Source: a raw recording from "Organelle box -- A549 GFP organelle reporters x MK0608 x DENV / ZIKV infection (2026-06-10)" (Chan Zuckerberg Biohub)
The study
Live A549 human lung adenocarcinoma cells carry one GFP organelle marker and one mCherry virus reporter. Wells combine MK-0608, an inhibitor of viral genome replication, or its solvent DMSO with no infection or infection by dengue or Zika virus.

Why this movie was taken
It is one of 16 fields of the Zika-infected, DMSO (vehicle) well; fields may overlap and are not independent replicates. Companion movies with this marker show infected cells with 30 µM MK-0608 and uninfected cells with either treatment. Top left: GFP-G3BP1, a stress granule marker (archive maximum projection, which may not span the whole cell depth). Top right: label-free phase, one plane. Bottom left: mCherry pAL17, a Zika translocation sensor; from general knowledge, not the record, such sensors are anchored in the endoplasmic reticulum and move into the nucleus once cut by the viral protease. Bottom right: merge, GFP green, mCherry magenta. Four frames at 0, 6, 12 and 18 h after the first; filming began a few hours after virus was added, dose not given. 0.352 µm per pixel. Fixed contrast, gamma 0.7; bright parts can saturate. Bleaching, drift and focus are uncorrected; cells can move, divide or detach unseen between frames.

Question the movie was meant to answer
Do the distributions of G3BP1 and the Zika sensor, and the cells' appearance, change over 18 h, and if so, when and in which cells?

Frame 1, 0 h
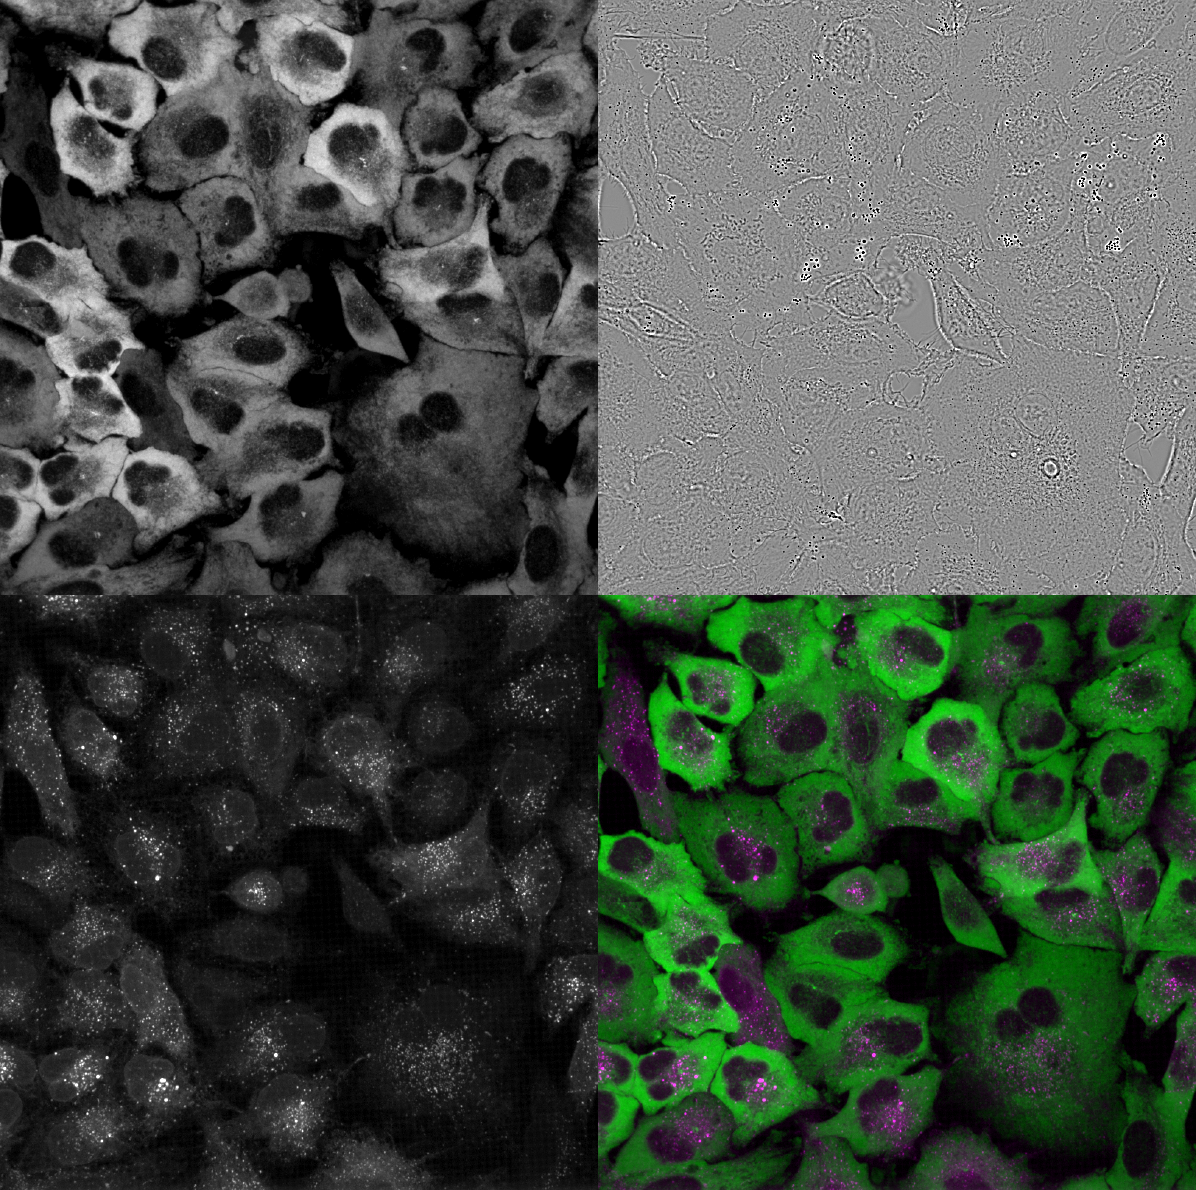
These A549 lung cells carry two reporters of a contest between virus and host. G3BP1 is an RNA-binding protein that normally stays dispersed in the cytoplasm. When translation initiation stalls, for instance after the double-stranded RNA sensor PKR phosphorylates eIF2α, G3BP1 condenses with released mRNAs into stress granules. Zika builds its replication sites on the endoplasmic reticulum and cleaves its polyprotein there with NS2B-NS3; sensors of this type are ER-anchored until that protease frees a fragment to enter the nucleus. In other work, Zika suppressed arsenite-induced stress granules (PMC5531678) and G3BP1 associated with its replication complexes (PMC6613768), so infection need not produce them. With only DMSO present, replication is not drug-restrained.

At this point most cells look unstressed: G3BP1 fills the cytoplasm evenly and is excluded from most nuclei, its level varying widely between cells. A few have small juxtanuclear specks, which uninfected cells also show, too sparse to call a stress granule response. The sensor is dim and cytoplasmic, with a faint rim around nuclei as expected for ER. Its many perinuclear puncta, perhaps endosomal or lysosomal deposits, are as common in uninfected cells, so they do not report infection. Many nuclei carry a faint even haze that also occurs without virus, and only about one measurable nucleus in eight has twice the sensor level of its surrounding cytoplasm. Cells are largely flat and spread, including a giant binucleate one; one small cell is rounded and blebbed. Protease activity is therefore not yet evident in most cells, whether or not virus has entered.

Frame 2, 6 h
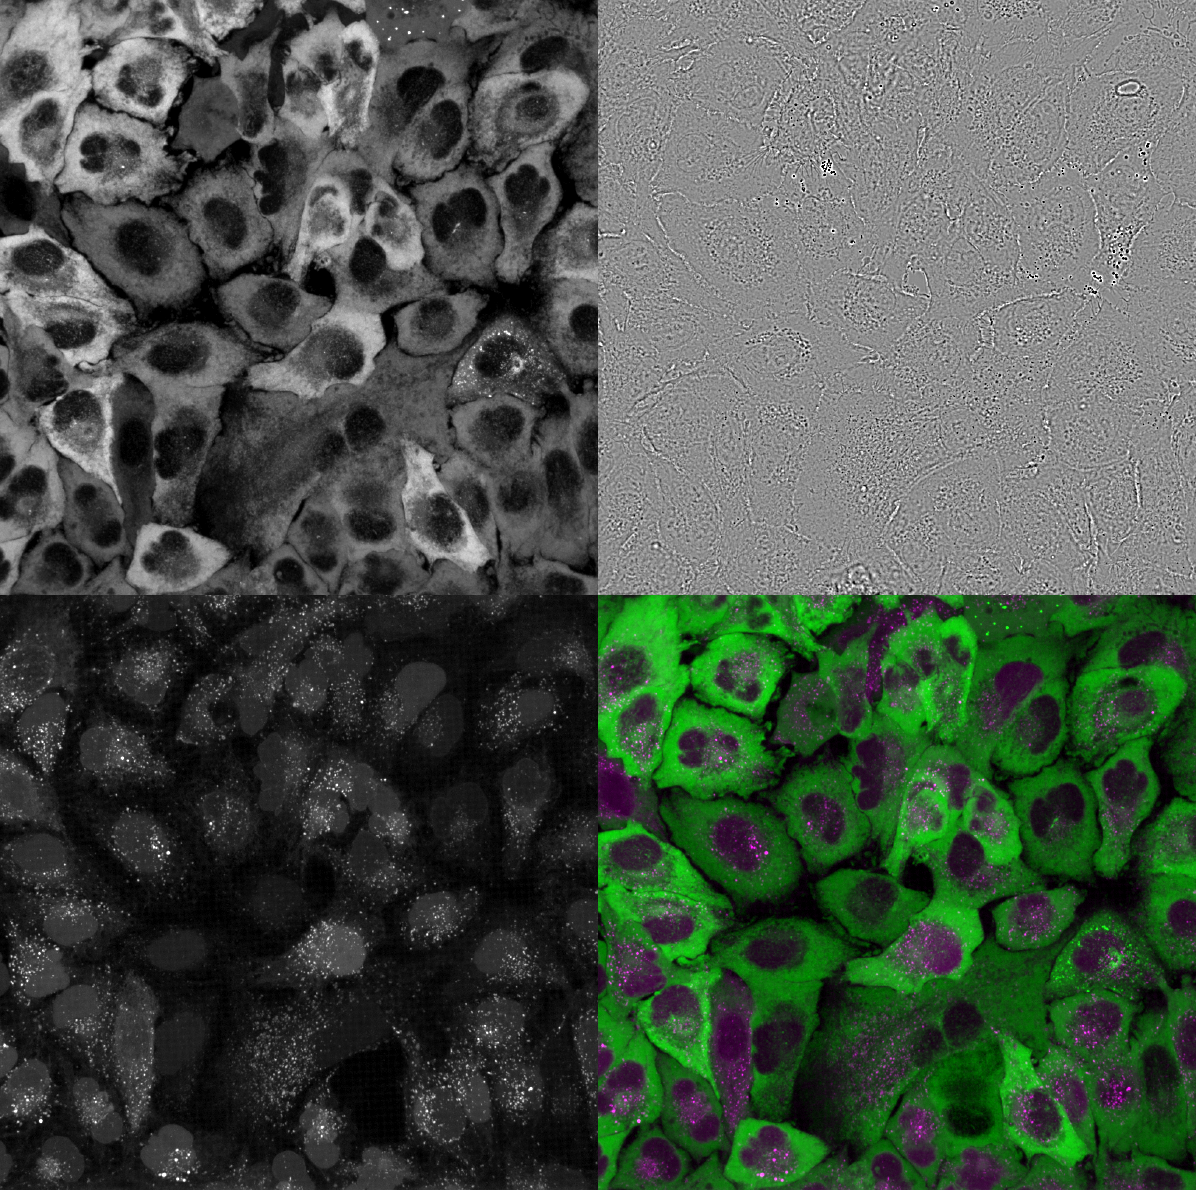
Viral protease has probably become active in many of these cells. The Zika sensor now fills numerous nuclei evenly, outlining whole, often lobed nuclei above the surrounding cytoplasm; about 70% of measurable nuclei now hold at least twice the sensor level of their cytoplasm, against about 13% at 0 h. This is what a freed fragment accumulating in the nucleus would look like, and it implies that viral protein is being made. In an uninfected DMSO field the share stays near 2% over the same six hours, which argues against drift of uncleaved sensor. The response is uneven. The giant binucleate cell's nuclei stay dim, perhaps because infection is later or absent there, or its sensor is weak, and an elongated G3BP1-poor cell still carries its strong sensor through the cytoplasm, with no clear excess in the nucleus. Perinuclear puncta persist and look unrelated to the shift.

G3BP1 remains dispersed in most cells with sensor-filled nuclei, so translocation does not require stress granules. One cell is an exception, with scattered bright G3BP1 foci and a juxtanuclear cluster enclosing a small ring, alongside nuclear sensor; a dim cell at the field edge also has foci. The scattered foci may be stress granules. The ring could instead be G3BP1 at a replication compartment, which in other work is usually a toroid around the centrosome (PMC13517270), or an aggregate. Cells have moved and some overlap, but most remain spread, without widespread rounding.

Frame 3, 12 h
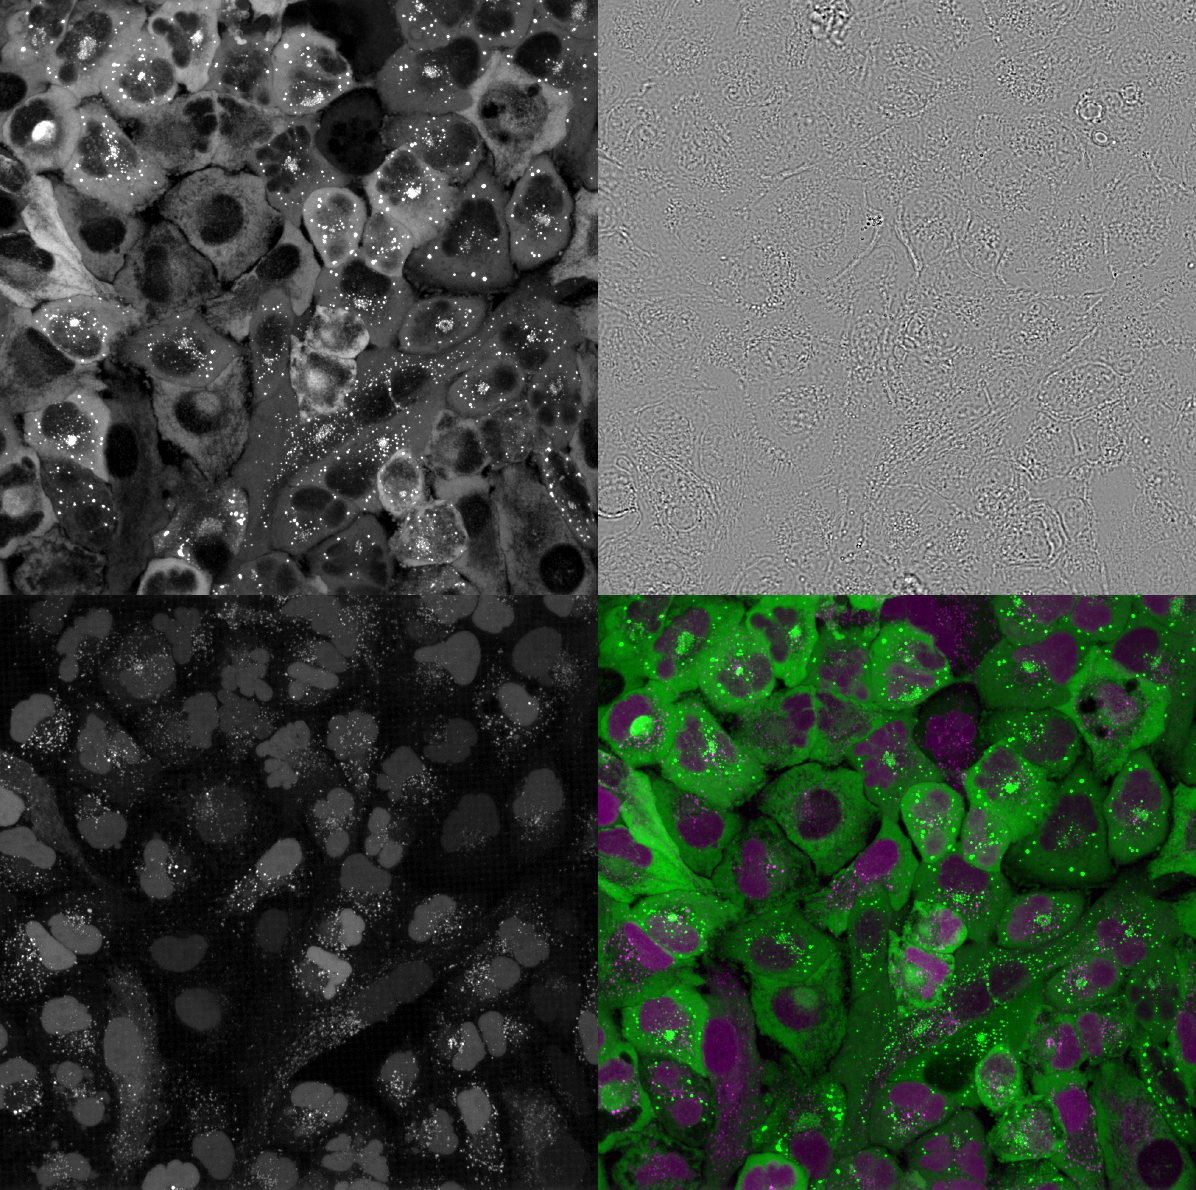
Many cells have now begun to condense G3BP1, a change that at population level follows the sensor's entry into nuclei. Where foci were exceptional at 6 h, numerous cells now carry scattered bright cytoplasmic foci, often with a juxtanuclear cluster or ring, and the brightest foci rise about thirtyfold in number. A matched uninfected field shows no such rise, so culture stress alone is an unlikely cause. Double-stranded RNA from replication may have activated PKR and stalled translation, assembling stress granules; in other work Zika-infected A549 cells phosphorylate eIF2α through PKR, but only after 12 h of infection (PMC10653888). The juxtanuclear clusters could instead be G3BP1 drawn to viral replication sites or aggregated; neither eIF2α phosphorylation nor viral RNA is shown. A few cells without foci hold a smooth G3BP1 dome that indents the nucleus, a different kind of accumulation. The foci are largely distinct from the sensor puncta, arguing against bleed-through.

The share of nuclei enriched in sensor hardly changes from 6 h, but the cytoplasm around them has lost roughly a third of its diffuse sensor and the brightest nuclei are brighter, consistent with continuing cleavage of the ER pool. The coupling between cells is loose: some with sensor-filled nuclei keep G3BP1 dispersed. In the giant binucleate cell, foci appear in the same interval in which nuclear sensor nearly doubles from a low level. A neighbour has foci but no detectable sensor at all, so lack of nuclear signal does not prove lack of infection. Several cells are compact and rounded, perhaps stressed or dividing, but most remain attached.

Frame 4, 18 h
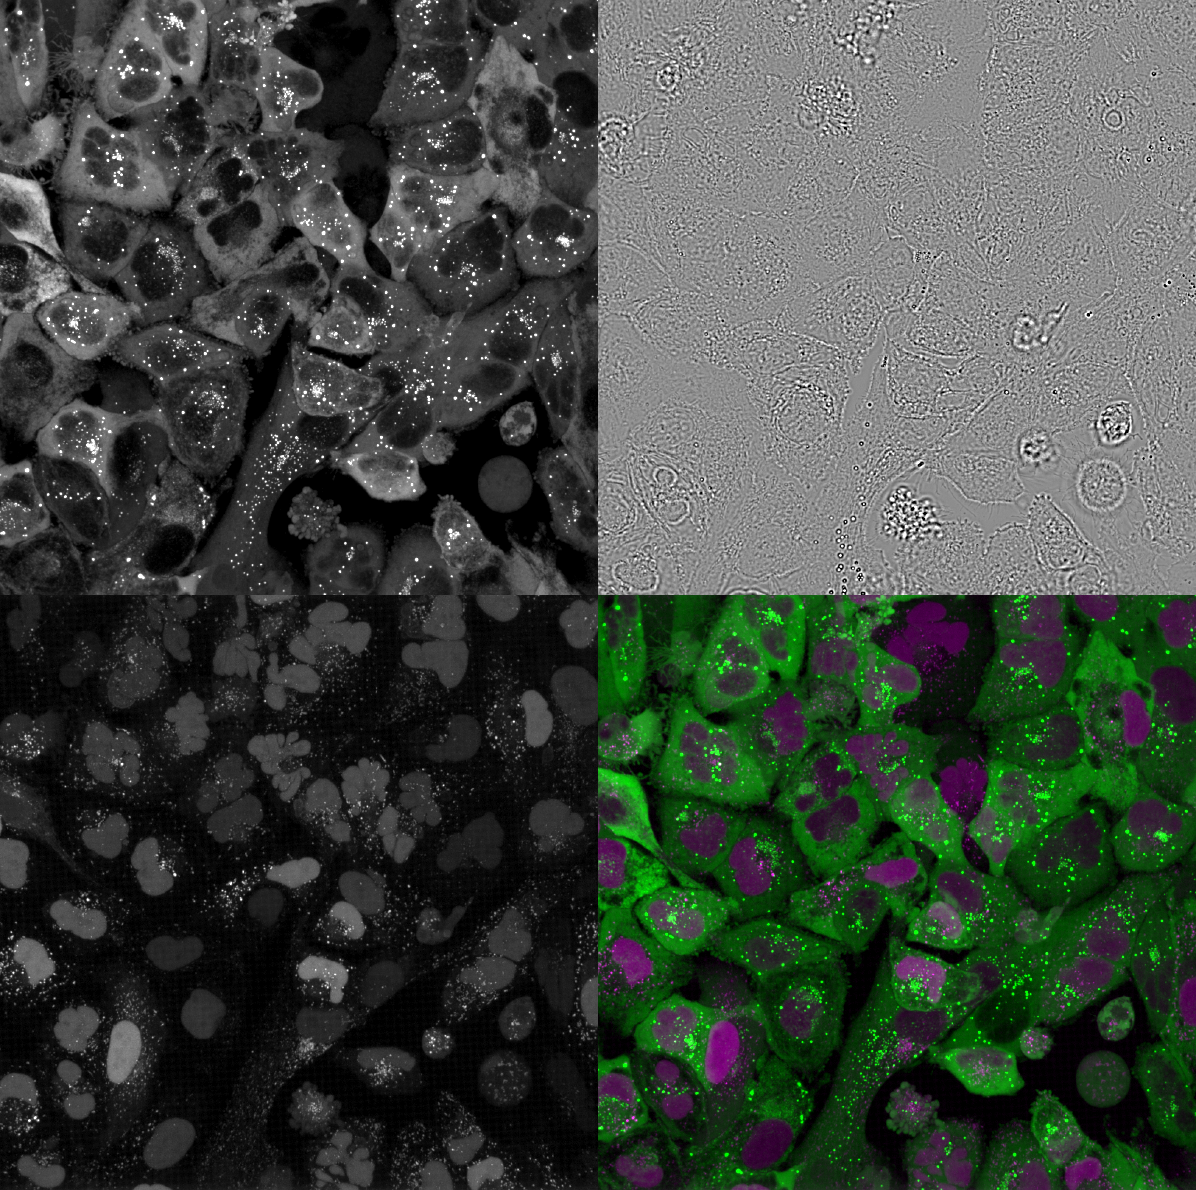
Some cells are now dying while much of the population remains attached with condensed G3BP1. Beside the giant binucleate cell, gaps have opened around blebbed, rounded bodies that resemble apoptosis, and further rounded bodies and retraction fibres lie elsewhere in the field. Zika damage or host-triggered death could explain these. One smooth, round cell has G3BP1 spread evenly without a nuclear gap and no clear foci. It may have lost compartment integrity, but it may equally be in mitosis, because similar cells occur in uninfected wells.

Foci persist in most cells, including the giant one, and appear in at least one neighbour that at 12 h had only dispersed G3BP1 and a smooth dome over its nucleus; foci now cluster where the dome was. The response is therefore sustained or renewed at population level, although six-hour sampling could miss granules dissolving and reforming. Nuclear sensor also persists while the cytoplasm stays depleted. The elongated G3BP1-poor cell, whose sensor was cytoplasmic at 0 and 6 h and mostly nuclear by 12 h, now has the brightest nucleus, about 2.5 times its 12 h level. It has also gained small foci that it lacked at 12 h, so here sensor entry came before visible condensation. Two still dimmer G3BP1 cells have strongly labelled, lobed nuclei but no visible foci, so protease output and condensation remain loosely coupled, or foci there are too faint to see.

Two compact cells beside the giant cell at 12 h appear to have spread again and now carry foci, so rounding did not always signal death.

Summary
Zika proteins are made on the endoplasmic reticulum, where the viral protease can cut the sensor and free a fragment to enter the nucleus. Separately, the host can halt translation and condense G3BP1 with mRNA into granules. At 0 h G3BP1 was dispersed in nearly all cells and few nuclei were enriched in sensor. By 6 h about 70% of measurable nuclei held at least twice the sensor level of their cytoplasm, probably reporting protease activity, while G3BP1 stayed dispersed except in rare cells. By 12 h that share had hardly changed, but the cytoplasm had lost much of its diffuse sensor, and many cells carried G3BP1 foci and juxtanuclear clusters. By 18 h both changes persisted, and blebbed, rounded bodies lay in gaps beside the giant binucleate cell and elsewhere, suggesting that some cells were dying. Across the population, protease output therefore appears to precede G3BP1 condensation, perhaps because replication intermediates must build up enough to trigger PKR; in other work PKR-dependent eIF2α phosphorylation in Zika-infected A549 cells is also late (PMC10653888). The two responses are loosely coupled within individual cells, and most cells stayed attached.

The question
Largely answered for the two reporters. The sensor enters many nuclei between 0 and 6 h, and its cytoplasmic pool empties further by 12 h; G3BP1 condenses mainly between 6 and 12 h and remains condensed at 18 h; probable death is clearest at 18 h. Most cells show sensor entry and many show foci, but some cells with sensor-filled nuclei keep G3BP1 dispersed, and one cell with foci has no detectable sensor. The giant cell gains foci as its weak nuclear sensor nearly doubles. The companion fields checked, one each for uninfected cells with DMSO or MK-0608, show neither a rise in nuclear sensor nor widespread foci over 18 h. With Zika and MK-0608, one field shows sensor entry later, reaching a similar share of nuclei only by 18 h, and foci in few cells. A second Zika and DMSO field repeats both changes, with slower sensor entry. This ties sensor entry and foci to infection and suggests that blocking replication delays both. The cause of death remains unassigned. Six-hour gaps, single control wells and moving cells prevent exact onset times or reliable tracking of most cells.

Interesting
1. G3BP1 forms several kinds of assembly: scattered foci, juxtanuclear clusters, sometimes with a ring, and in a few cells a smooth dome indenting the nucleus. In one cell a dome at 12 h gave way to clustered foci by 18 h. The clusters and rings may be G3BP1 at replication compartments, which in other work are usually toroids around the centrosome (PMC13517270); the foci may be stress granules. The difference is clear, its meaning uncertain. Stain for double-stranded RNA, eIF3, phospho-eIF2α and a centrosome marker, and test whether cycloheximide dissolves each.

2. Deeply lobed nuclei seem more common by 12 and 18 h, some divided into many petals. Lobed nuclei also occur at 0 h and in uninfected wells, so lobing alone does not report infection. A growing replication compartment could indent the nucleus; abnormal mitosis is an alternative. Confidence that infection increases lobing is low, since sensor entry makes nuclear outlines easier to see. Measure shape with a DNA dye in all wells, alongside staining for viral NS3 and lamin.

3. At 12 and 18 h the cells with the least G3BP1 have strong nuclear sensor but no visible foci, whereas another G3BP1-poor cell gains small foci only at 18 h, after its sensor has entered the nucleus. Low G3BP1 may limit or delay condensation, or dim foci may escape detection. Confidence is moderate for the pattern, low for the cause. Titrate G3BP1 expression and stain endogenous G3BP1 and TIA-1.

